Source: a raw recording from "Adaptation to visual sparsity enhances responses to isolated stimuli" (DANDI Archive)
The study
The authors image genetically targeted motion-vision neurons in the optic lobe of living, head-fixed Drosophila by two-photon microscopy while the fly views light and dark patterns. They ask whether and how responses depend on stimulus sparsity, that is, whether contrast changes are rare and isolated or dense. The optic lobe is built of repeating columns serving neighbouring points of the visual field, with ON (brightening) and OFF (darkening) pathways.

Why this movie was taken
It is one of many recordings of different cell types and flies, not chosen for what it shows. Mi1 neurons (ON-pathway medulla cells) of a female, 2-7 days old (listed genotype +;ArcLD;R19F01), express the voltage sensor ArcLight, slightly dimmer when depolarised. One plane. Top: fluorescence. Bottom: difference from each pixel's clip median (grey none, white brighter, black dimmer). First minute of 15 min; 156 frames, each averaging 5 raw frames (about 0.38 s), so faster changes are blurred. Times assume 13 frames/s; the file also carries a conflicting rate of 3. Background subtracted, smoothed (more in the bottom panel); motion and bleaching not corrected by the movie's makers. Paired black and white edges may be tissue motion, faint stripes stray stimulus light, speckle photon noise. Stimuli and their times are not recorded; scale unknown; the view may be rotated or mirrored.

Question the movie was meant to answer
Does Mi1 fluorescence change during visual stimulation, and if so where, when and in which direction?

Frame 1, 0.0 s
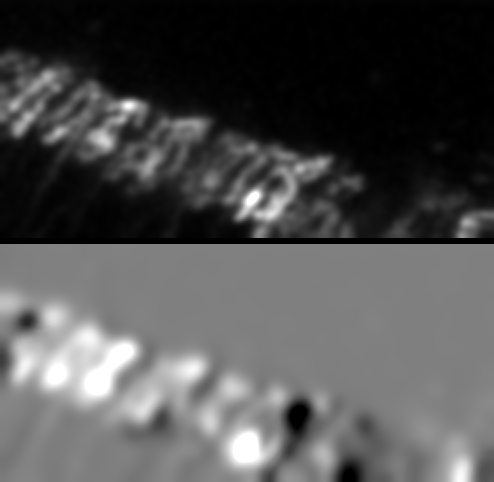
Mi1 neurons sit one per medulla column, so this row of repeating ArcLight-labelled arbors is a strip of the fly's map of visual space. From other work, L1 hyperpolarises to brightening and releases less glutamate, which relieves inhibition of the ON pathway through the chloride channel GluClα, with GABA contributing too (PMC6845231). Brightening therefore depolarises Mi1, which with Tm3 supplies most synaptic contacts onto direction-selective T4 cells (PMC5435463), whose dendrites lie in layer M10. Each arbor here fills the whole band, thin axons join it on one side, and neither cell-body fibres nor somata are visible beyond the opposite, free edge. These are therefore more probably the M9–10 output arbors than the M1 and M5 input arbors, although a single plane of unknown orientation cannot settle this.

The experiment asks whether isolated or crowded contrast changes alter these voltages. Because ArcLight dims on depolarisation, a column excited by light should darken against its median.

At this moment most columns on one side of the band are brighter than their own median, which taken literally would mean Mi1 is more hyperpolarised than usual. I would not read it so: a first frame precedes most bleaching, and the tissue is displaced along the band and probably in depth, as the adjacent bright and dark patches farther along suggest. Resting voltage and any visual response remain undetermined.

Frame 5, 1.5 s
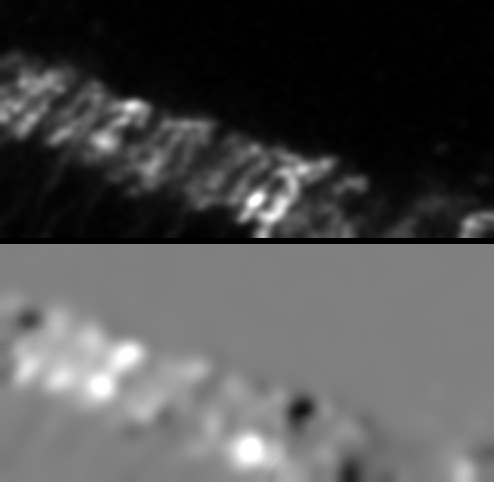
Mi1 ArcLight signal seems to fall along most of the strip, but most of this is tissue sliding back toward its usual position. The excess over each column's median barely changes for the first 0.8 s, then drops by 1.2 s as the arbors slide along the band, losing most of their initial offset. Once that slide is allowed for, the strip as a whole dims by only about 2%. The patches that were darker than their median also recover, which shared depolarisation or bleaching alone would not produce. Processes at one end change shape, so the depth has probably shifted slightly as well.

Nothing suggests that the screen brightens here: the stray light in the unlabelled area beyond the arbors, the only trace of the stimulus in this recording, stays steady. A 2% decline is about what early bleaching could cause, although slow voltage drift or depth change would look the same. This stretch therefore serves as a baseline, and no column shows a separable visual response yet.

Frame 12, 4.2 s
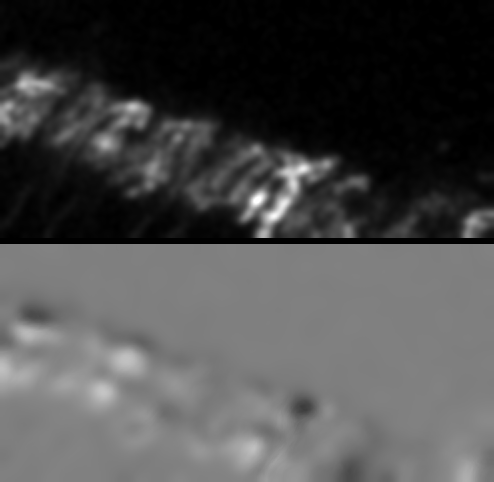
The Mi1 strip dims by about 9% within 0.4 s at 4.2 s, just as the stray screen light first rises, so a broad ON depolarisation probably contributes. Until 3.8 s that light is steady and the strip's summed signal, with sliding allowed for, varies by only a few percent. At the light step the end column's neighbouring arbor, the mid-strip loops and the process beside the brightest neurite all dim together, as expected when brightening relieves inhibition of Mi1.

Movement acts too, and part of it comes before the light. Between 3.5 and 3.8 s the arbors slide along the band, the looped process near the brightest column becomes straighter, and the arbors at the far end take on a new pattern. Mi1 neurites do not remodel in under a second, so the plane is probably cutting the same cells at a different depth. A dark margin along the free edge beside brighter membrane indicates a slip toward the axons. Muscle or gut movements could displace the brain this way, although no cause is visible.

At 4.2 s the brightest neurite hardly dims while other arbors lose much more, so depth change probably enlarges the apparent response. One event cannot separate the two.

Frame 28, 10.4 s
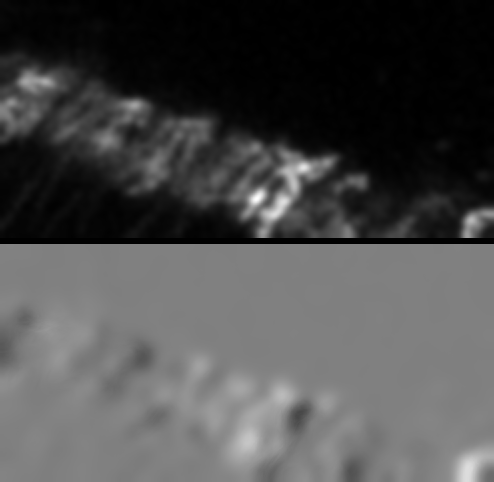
Mi1 neurons now show a broad voltage change tied to light. Stray screen light stays high until about 6 s, and the strip stays below its earlier level. When that light falls at 6.2 s, the strip brightens by about 9% within one frame, in the brightest neurite, mid-strip loops and several arbors together, while arbor shapes change little. Depolarisation during light and repolarisation after it explain this well, and the reversal rules out bleaching. The neurite's deeper dip at 5.4 s, however, comes over a second after light onset and far exceeds the change in most arbors, so a brief focus shift probably adds to it.

The light rises again at 8.1 s. The strip dims by about 5%, then recovers gradually by 10.0 s although the light stays on, as an adapting ON response would.

At 10.4 s the light falls, yet the strip dims instead of brightening. The brightest neurite and the end column's neighbour drop, the process beside that neurite brightens and arbor outlines change. Opposite changes in neighbouring membrane point to a depth shift, which hides whatever voltage change followed light offset.

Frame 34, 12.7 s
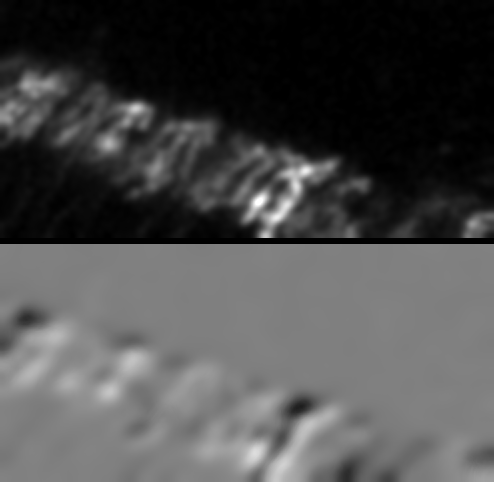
The Mi1 strip dims by about 5% at 12.3 s as stray screen light rises for the third time, the direction expected of an ON depolarisation. The brightest neurite, the membrane beyond it and the end column dim most, before the large displacement begins.

That agreement needs caution, because the strip also dims at 11.2 s, when the light is low. The brightest neurite then darkens along more of its length and largely recovers by 11.9 s, so this earlier dip is not a response to brightening. Between 11.2 and 11.5 s several arbors gain bright-dark flanks as membrane slides along the band, and movement or focus change probably accounts for the dip.

The last step, at 12.7 s, is the clearest movement: dark margins appear along the free edge beside brighter arbors in several columns, the brightest neurite gains parallel dark and bright edges, and the axons become fainter while the arbor loops look crisper. The tissue has slipped toward the axons, with a probable depth change, while the light remains on. This hides how long the depolarisation lasts.

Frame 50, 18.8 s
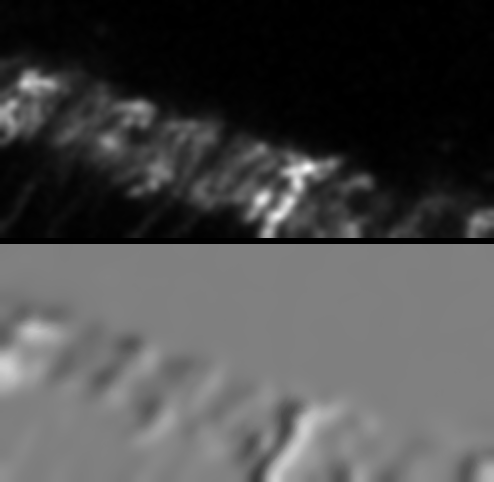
The medulla moves back and forth between similar positions while the light goes off and on beneath it, so the Mi1 response is only partly visible. The displacement pattern seen at 12.7 s has largely faded by 14.6 s, returns almost unchanged at 15.8 s, then comes and goes several times until about 17.3 s. Tissue revisiting one position explains this well, and its reversals rule out bleaching.

Stray screen light falls at about 14.2 s without a clear brightening of the strip. When it rises at 16.2 s, the strip dims by about 3% and the brightest neurite loses more, as a broad ON input would produce. The strip then recovers by 17.3 s and dims again at 17.7 s, with the light still on, so the later dip is more probably movement. It includes the two patches in the end column's neighbouring arbor, which therefore do not report the light reliably.

By 18.5 s the light is off, and the end column and brightest neurite brighten, the direction of repolarisation. By 18.8 s, however, the arbors have slid along the band, which gives neighbouring arbors alternating bright and dark flanks. Sharper axons suggest a small depth change too, so the size of the offset response is uncertain.

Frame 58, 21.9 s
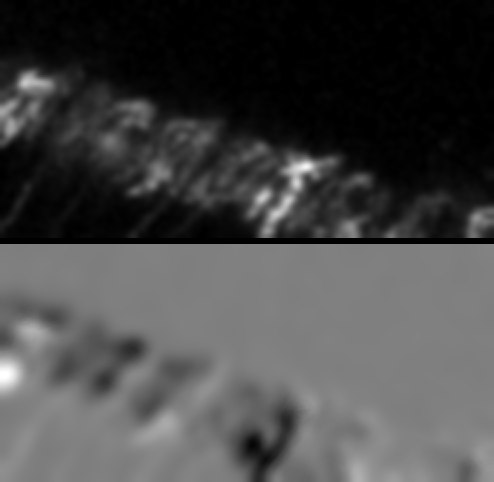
The strip dims by about 10% at 20.4 s as stray screen light rises, so an ON depolarisation probably contributes to the dark period that follows, but movement contributes too. At 19.6 s, before the light, a slide along the band had already dimmed the strip. At 20.0 s the dark flank beside the brightest neurite nearly vanishes and many columns sit slightly above their median, as if the tissue had briefly come back toward its usual place. The flank returns at 20.4 s together with the light.

The dimming deepens until 21.9 s, when the light is still on. Its bright partner fades, leaving mostly unpaired dimming along the neurite and in several neighbouring arbors. Depolarisation kept up by light would dim membrane without a bright partner. It would not, however, brighten the end column's lower arbor, sharpen the axons or make the bright neurite look thinner, all of which a depth change can do. The end column's neighbour loses about a quarter of its signal by 21.5–21.9 s, far more than most arbors. Light-driven depolarisation and a change of depth therefore probably overlap here, with depth setting most of the pattern.

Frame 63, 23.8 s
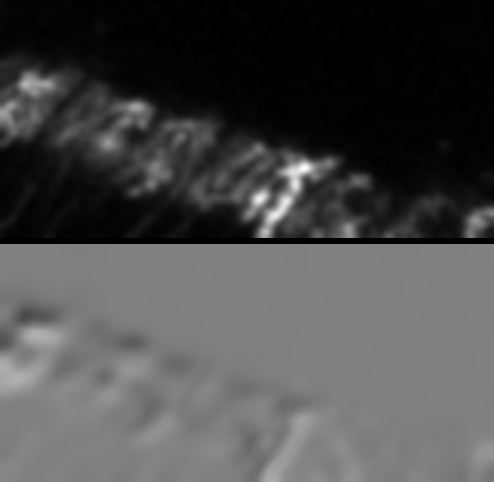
The Mi1 strip regains about 10% of its signal at 22.3 s, within 0.4 s of the stray screen light falling, as repolarisation after a broad ON response would produce. The brightest neurite, mid-strip loops and the end column all brighten. Part of the recovery may still be tissue returning toward its usual depth, because arbors that had been most affected by depth recover most.

At 22.7 s, with the light low, the brightest neurite brightens further while the end column's neighbouring arbor dims again, and by 23.1 s that arbor partly recovers. A shared voltage change would not do that, whereas membrane moving back and forth through the plane would.

The step to 23.5 s dims several arbors and takes much of the brightest neurite's excess, with arbor shapes almost unchanged. It resembles a depolarisation, but the light has not risen, so brightening of the screen cannot explain it. A small depth change or an intrinsic fluctuation could. By 23.8 s dark margins along the free edge beside brighter membrane in several columns show a slight slip toward the axons.

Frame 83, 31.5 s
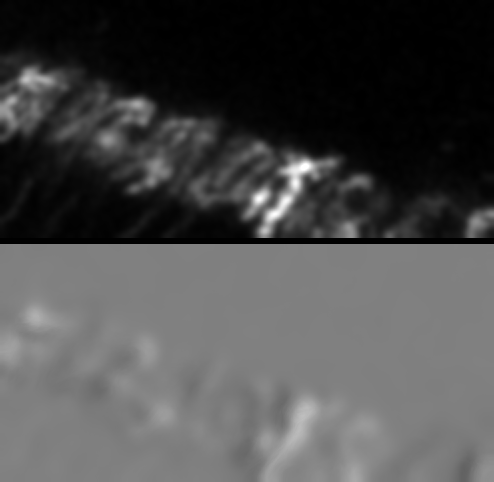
The Mi1 strip gives its clearest light-locked voltage response so far. Stray screen light rises at 24.2 s and the whole strip dims by about 9%, most strongly along the brightest neurite. By 25.0 s most of this is gone although the light stays on. So large and short a dip probably combines a transient ON depolarisation with a small movement. The dark margins of the free edge have also gone by 25.0 s.

From then until 31.5 s the tissue stays close to one position, which makes membrane voltage easier to read. When the light falls at 26.5 s the strip brightens by about 4%, and the brightest neurite stays above its median through 27.7 s. When the light rises at 28.5 s the strip loses about 4%, with the neurite, mid-strip loops and membrane beyond them dimming together and no paired edges. The initial dip partly relaxes by 28.8 s, and the neurite regains its full excess as the light goes off at 30.4–30.8 s. Relief of inhibition by brightening, then repolarisation after offset, explains this sequence better than a focus shift, which would have to follow the light each time.

By 31.5 s the end column is also bright, with a dark flank beside the neurite, so a slight slip adds to the offset brightening.

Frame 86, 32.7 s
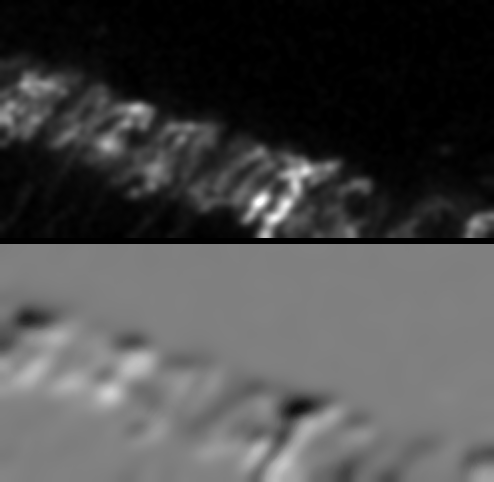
The Mi1 strip begins a modest shared dimming that coincides with light, then the tissue moves. Excess ArcLight signal in a few arbors fades slightly by 31.9 s, before any change in the screen. At 32.3 s the stray screen light rises partway through the averaged frame, and the brightest neurite drops to near its median while the membrane beyond it and the end column also dim slightly. Arbor shapes barely change. This is what the start of an ON depolarisation should look like, though the step is small and the tissue may already be slipping slightly.

Within the next 0.4 s the medulla jumps toward the axons. Dark margins appear along the free edge beside brighter membrane in many columns at once, as at 12.7 s. The axons fade and the bright neurite's outline breaks up, suggesting a depth change too. This recurring displacement probably comes from the fly's own body movements. The light is fully on by then, and the jump hides how far the depolarisation goes.

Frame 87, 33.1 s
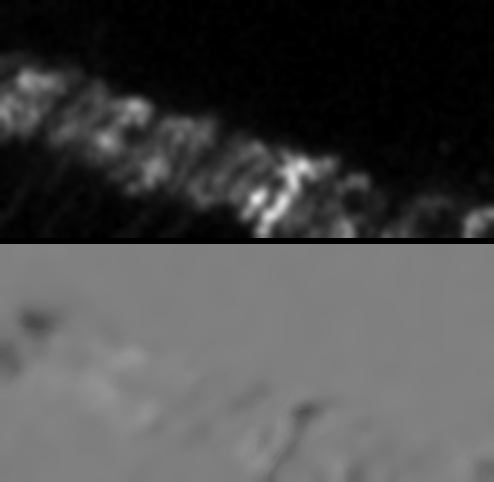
The medulla springs back within 0.4 s, so the jump toward the axons at 32.7 s was a brief excursion, as expected of elastic tissue tugged by a short body movement. The dark margins of the free edge and their bright partners fade together across many columns, and most Mi1 arbors return near their median. Voltage would not reverse both signs at once along the strip.

What remains is mostly dimming without a bright partner, along the brightest neurite, strongest at the end near the free edge, and in two patches of the end column. The stray screen light is still on, so ON depolarisation of these columns is a reasonable part of the explanation. However, the arbors look softer and their fine processes merge, so a slightly different depth, or movement during averaging, would also dim the brightest membrane most. The end column's neighbour sits slightly above its median, so the response is uneven along the strip or masked there by depth.

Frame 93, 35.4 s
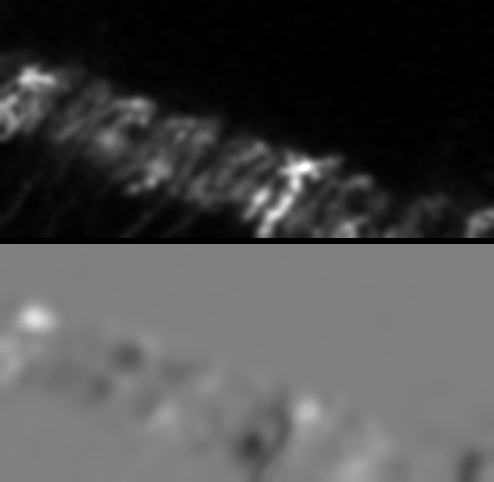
The Mi1 strip brightens by about 11% at 34.6 s, in the frame after the light goes off, as repolarisation after an ON response would produce. The stray screen light has been high since 32.3 s and is falling during the 34.2 s frame. The brightest neurite, mid-strip loops, end column and membrane at the far end all rise together, with few paired edges and little change in arbor shape.

The dip just before it, at 34.2 s, is less telling. It comes almost 2 s after light onset, the arbors slide along the band at that moment, and the same patches dim again at 35.0 s with the light low. A small slip therefore explains much of the dip and may exaggerate the rebound.

From 35.0 s the brightest neurite's dark flank faces a bright one on its other side, as expected if membrane slides along the band. By 35.4 s the end column's free-edge arbor brightens strongly, neighbouring arbor patches stay dim and the axons sharpen. The plane has probably changed depth as well, so this local brightening is not reliable evidence of hyperpolarisation.

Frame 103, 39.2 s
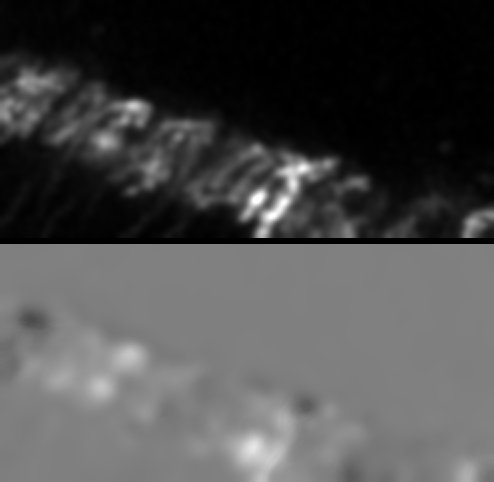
Mi1 neurons show another light-locked response, before the tissue changes depth. At 36.5 s the stray screen light rises and the strip dims by about 4%, in the end column, brightest neurite and the membrane beyond it, with little change in shape. The neurite is above its median again by 37.3 s while the light is still on, as an adapting ON response would be. At 38.8 s the light is off and the strip brightens by about 5%, the direction of repolarisation. The process beside the neurite, which dimmed at 36.5 s, brightens strongly with it.

At 39.2 s the 35.4 s pattern reappears almost inverted. The end column's free-edge arbor goes from well above its median to below it, two patches in a neighbouring arbor and the process beside the brightest neurite go from dim to bright, and that neurite's end near the free edge does the reverse. Mid-strip loops sharpen as some membrane farther along fades. Opposite voltage swings in so many matched places are unlikely, so the medulla has probably crossed from one side of its usual depth to the other. Repolarisation after light offset may add to the overall brightness, but the pattern is set by depth.

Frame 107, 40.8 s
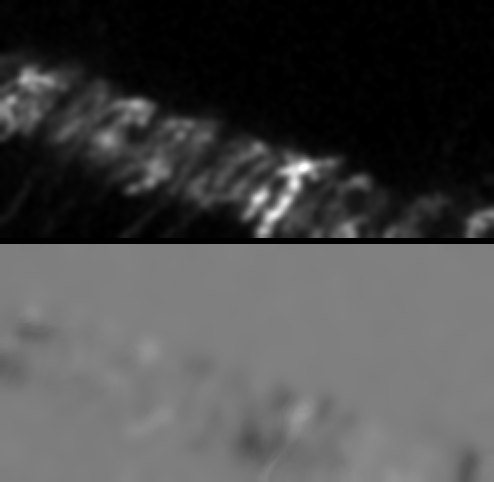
Mi1 neurons give one of their cleanest broad responses at 40.8 s, just after the medulla recoils toward its usual position. The displaced pattern persists at 39.6 s with stronger dark margins along the free edge, so the 39.2 s excursion included a slip toward the axons as well as the depth change. By 40.0 s these margins and the bright arbor patches fade together, as elastic return predicts and a single shared voltage change would not.

At 40.4 s the strip lies near its median, the brightest neurite keeps its excess ArcLight signal, and the screen is still dark. At 40.8 s the stray screen light is on and the strip loses about 6% within one frame. The neurite, end column, mid-strip loops, the process beside the neurite and the membrane beyond it all dim together, which a broad ON input should produce. The arbors slide only slightly along the band. The process beside the neurite dims most, as it did at 35.4 s in the dark, so a small depth change may add to the response, but the timing favours depolarisation. Recovery is not yet visible.

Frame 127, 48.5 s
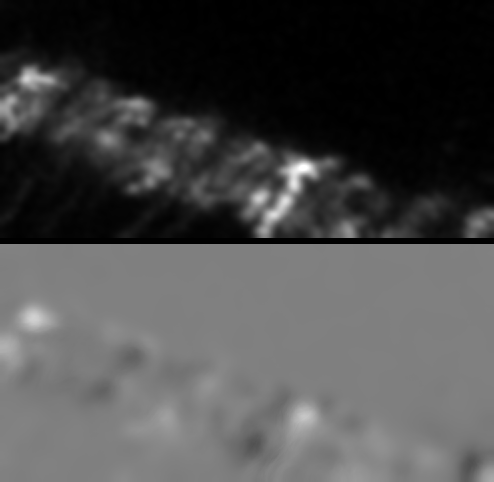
Mi1 voltage follows the screen through another full cycle before the tissue changes depth. The strip recovers by 41.2 s although the light stays on, as an adapting response would, then sits slightly below its median. After the stray screen light falls at about 42.3 s it brightens by about 4%, and by 43.5 s the brightest neurite has regained its excess along its length. When the light rises at 44.6 s the strip dims by about 3% and mostly stays low until 46.2 s. Offset brightening and onset dimming again match repolarisation and ON depolarisation, with arbor shapes similar. Two patches in the end column's neighbour start dimming at 44.2 s, before the light, and recover during it, so they follow movement more than the screen.

The light falls at 46.9 s without the usual brightening. By 47.3 s the end column's free-edge arbor is far above its median, while those two patches and the process beside the neurite darken. This same combination appeared at 35.4 s and nearly inverted at 39.2 s, which favours a recurring depth change that hides the offset response. It weakens by 48.5 s as fine processes blur, suggesting partial return rather than full recoil.

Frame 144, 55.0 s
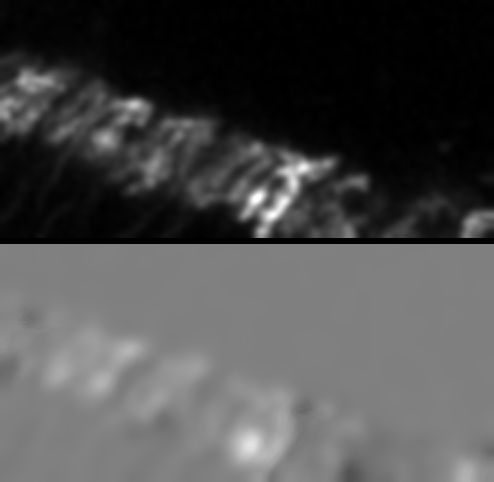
The Mi1 strip brightens by about 8% at 55.0 s, just as the stray screen light goes off, so repolarisation probably adds to a change of depth. The pattern largely recreates that of 39.2 s: the neighbouring arbor's two patches and the process beside the brightest neurite rise well above their median, the end column's free-edge arbor falls slightly below its own, and the arbor loops sharpen. Those opposite changes need a depth shift, this time with few dark free-edge margins and so little slip.

Earlier in the interval the strip dims by about 5% at 48.8 s when the light rises, across the end column, loops and brightest neurite, and it is back near its median from 49.6 s while the light stays on. The displaced pattern nearly vanishes at 49.6 s and returns weakly by 50.8 s, as expected of tissue rocking between positions.

The light rises again at 52.7 s. The strip has already begun to dim at 52.3 s, but the dimming deepens with the light to 53.1–53.5 s and spreads to the end column, neurite and more arbors. ON depolarisation is therefore likely here, although the neurite's parallel bright and dark edges show that sliding along the band contributes.

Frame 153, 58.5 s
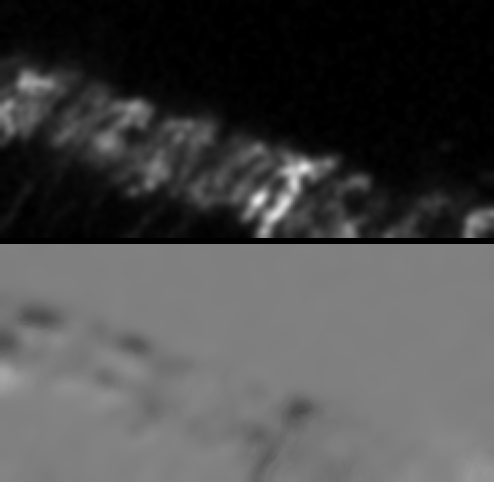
The Mi1 strip stays near the 55.0 s depth for most of this interval, and the light response is weak beneath movement. At 55.4 s, with the stray screen light low, the neighbouring arbor's patches and the process beside the brightest neurite lose most of their excess ArcLight signal, and it partly returns by 55.8–56.2 s while the loops keep their shape. Screen brightening cannot explain this dip, so a short rocking toward usual depth is more likely.

The light rises at 56.9 s, and the strip then dims by only about 1%. The brightest neurite and the membrane beyond it drop slightly, but a large slide along the band begins in the same frame, so an ON depolarisation is possible but not separable. From 56.9 to 57.7 s the neurite's dark flank deepens, nearly vanishes and returns beside a brighter edge as the sliding continues. The neurite's end near the free edge stays dim from before the light, as at 39.2 s, so this probably reflects position rather than sustained depolarisation.

By 58.5 s, with the light still on, dark free-edge margins lie over brighter membrane in the end columns and the loops soften, indicating a slip toward the axons with a depth change.

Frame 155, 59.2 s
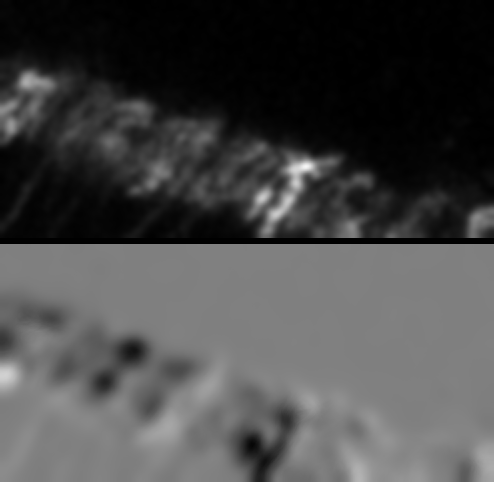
The medulla slides along the band and then probably changes depth as the light goes off, repeating the displaced pattern of 20.4–21.9 s. At 58.9 s the slip of 58.5 s partly relaxes, while the brightest Mi1 neurite gains a dark flank facing a bright one and several columns shift the same way. By 59.2 s that bright flank has largely faded, and deep dimming remains in the neurite, the process beside it and the two patches of the end column's neighbour.

The stray screen light is low by 59.2 s, so ON depolarisation should be ending and ArcLight should brighten. The strip instead dims by about 9%, the end column's lower arbor stays bright, the axons sharpen and the neighbouring arbor loses its crisp outline. A return to the earlier displaced depth explains all of these, and it shows that this pattern does not need light. The similar dimming at 20.4–21.9 s, though it occurred in light, was therefore probably shaped mainly by depth.

Across the minute Mi1 fluorescence changes both ways: movement makes the largest local changes, while broad dimming of a few percent follows the onset of light cycle after cycle.

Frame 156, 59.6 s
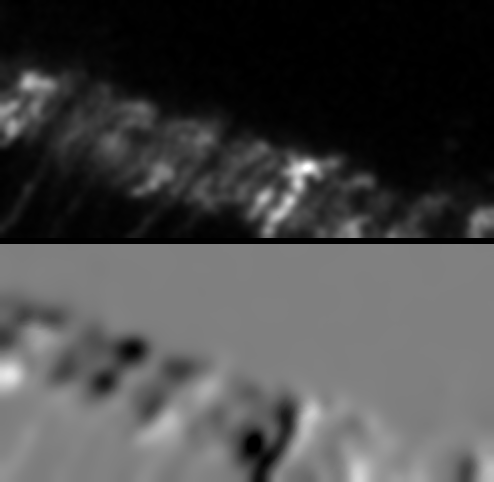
The medulla slides a little farther along the band, away from the end column, while probably staying near the displaced depth reached at 59.2 s. The brightest Mi1 neurite moves slightly in that direction: its dark flank deepens and lengthens, and the bright flank on its other side, nearly gone at 59.2 s, returns. Mid-strip arbors strengthen their bright and dark edges together, as sliding membrane would and a shared voltage change would not.

The two patches in the end column's neighbour stay dark, and the end column's lower arbor stays bright, so the tissue has not yet recoiled. The stray screen light remains low, so ongoing ON depolarisation is not expected, and the strip as a whole stays as dim as at 59.2 s. Displacement therefore hides any repolarisation after light offset. The returning bright flank could include some recovery in that one neurite, but the deepening dark flank beside it makes movement the better explanation.

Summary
Mi1 neurons repeat once per medulla column, so the labelled strip maps neighbouring points of visual space; the arbors are probably the M9–10 outputs. From other work, brightening reduces L1's glutamate release and relieves inhibition of the ON pathway through GluClα, with GABA contributing (PMC6845231). Mi1 then depolarises and helps drive T4 cells; ArcLight should dim.

Two processes overlap in this movie. First, stray screen light in the unlabelled area rises at 4.2 s and then about every 4.1 s, staying on for about 2 s. The strip dims by 4% on average at all 14 onsets, then often recovers partly while the light stays on. It brightens at 10 of 14 offsets. The clearest cases are 24.2, 28.5, 36.5 and 40.8 s for onset, and 6.2, 26.5 and 34.6 s for offset.

Second, the tissue rocks between recurring positions. Slips toward the axons put dark margins along the free edge at 12.7 and 32.7 s, the latter springing back by 33.1 s. Probable depth changes appear at 35.4 and 47.3 s, with nearly the inverse at 39.2 and 55.0 s. A third displaced pattern at 21.9 s returns at 59.2 s. The early fade reflects movement plus some bleaching.

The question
Yes: Mi1 fluorescence changes with visual stimulation, falling in light and rising in darkness, as ArcLight should if brightening depolarises Mi1. The stimulus timing is inferred from stray light, because no record of it exists. In frames where the tissue is well aligned the strip is about 3% dimmer in light, so movement alone does not explain it. The fold-average is strongest at onset and at offset. Three other flies' Mi1 recordings from this dataset dim by a similar amount in the same phase; a fourth, with strong drift, does not.

The response is broad but uneven: about 4–6% in the end column's free-edge arbor, the brightest neurite, the mid-strip loops and the membrane beyond the neurite. It is little or absent in the end column's neighbour, where depth changes dominate. A detector effect of stray light is not fully excluded, but this unevenness and the decay during light argue against it. The largest local changes, at 39.2, 55.0 and 59.2 s, are mainly depth. The stimulus looks like a broad flash, so this minute cannot test sparsity.

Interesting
1. The light response often shrinks while the light stays on and reverses after it goes off. This could be adaptation in Mi1 or in its inputs, or lateral inhibition; confidence is moderate because each frame averages 0.38 s. Unaveraged, motion-corrected traces aligned to the stimulus log would give its true time course.

2. The medulla revisits similar positions (35.4 and 47.3 s; 39.2 and 55.0 s; 21.9 and 59.2 s). I am confident of the recurrence, and the amount of movement did not peak at light onset. Repeated muscle or gut movements are a guess. Filming legs, proboscis and abdomen alongside a voltage-insensitive second fluorophore would test it.

3. One neurite stays much brighter than its neighbours and shows one of the largest responses, also in fractional terms. It may express more ArcLight, lie better in the plane, or be a different cell type labelled by the driver. A depth stack and single-cell labelling would identify it.

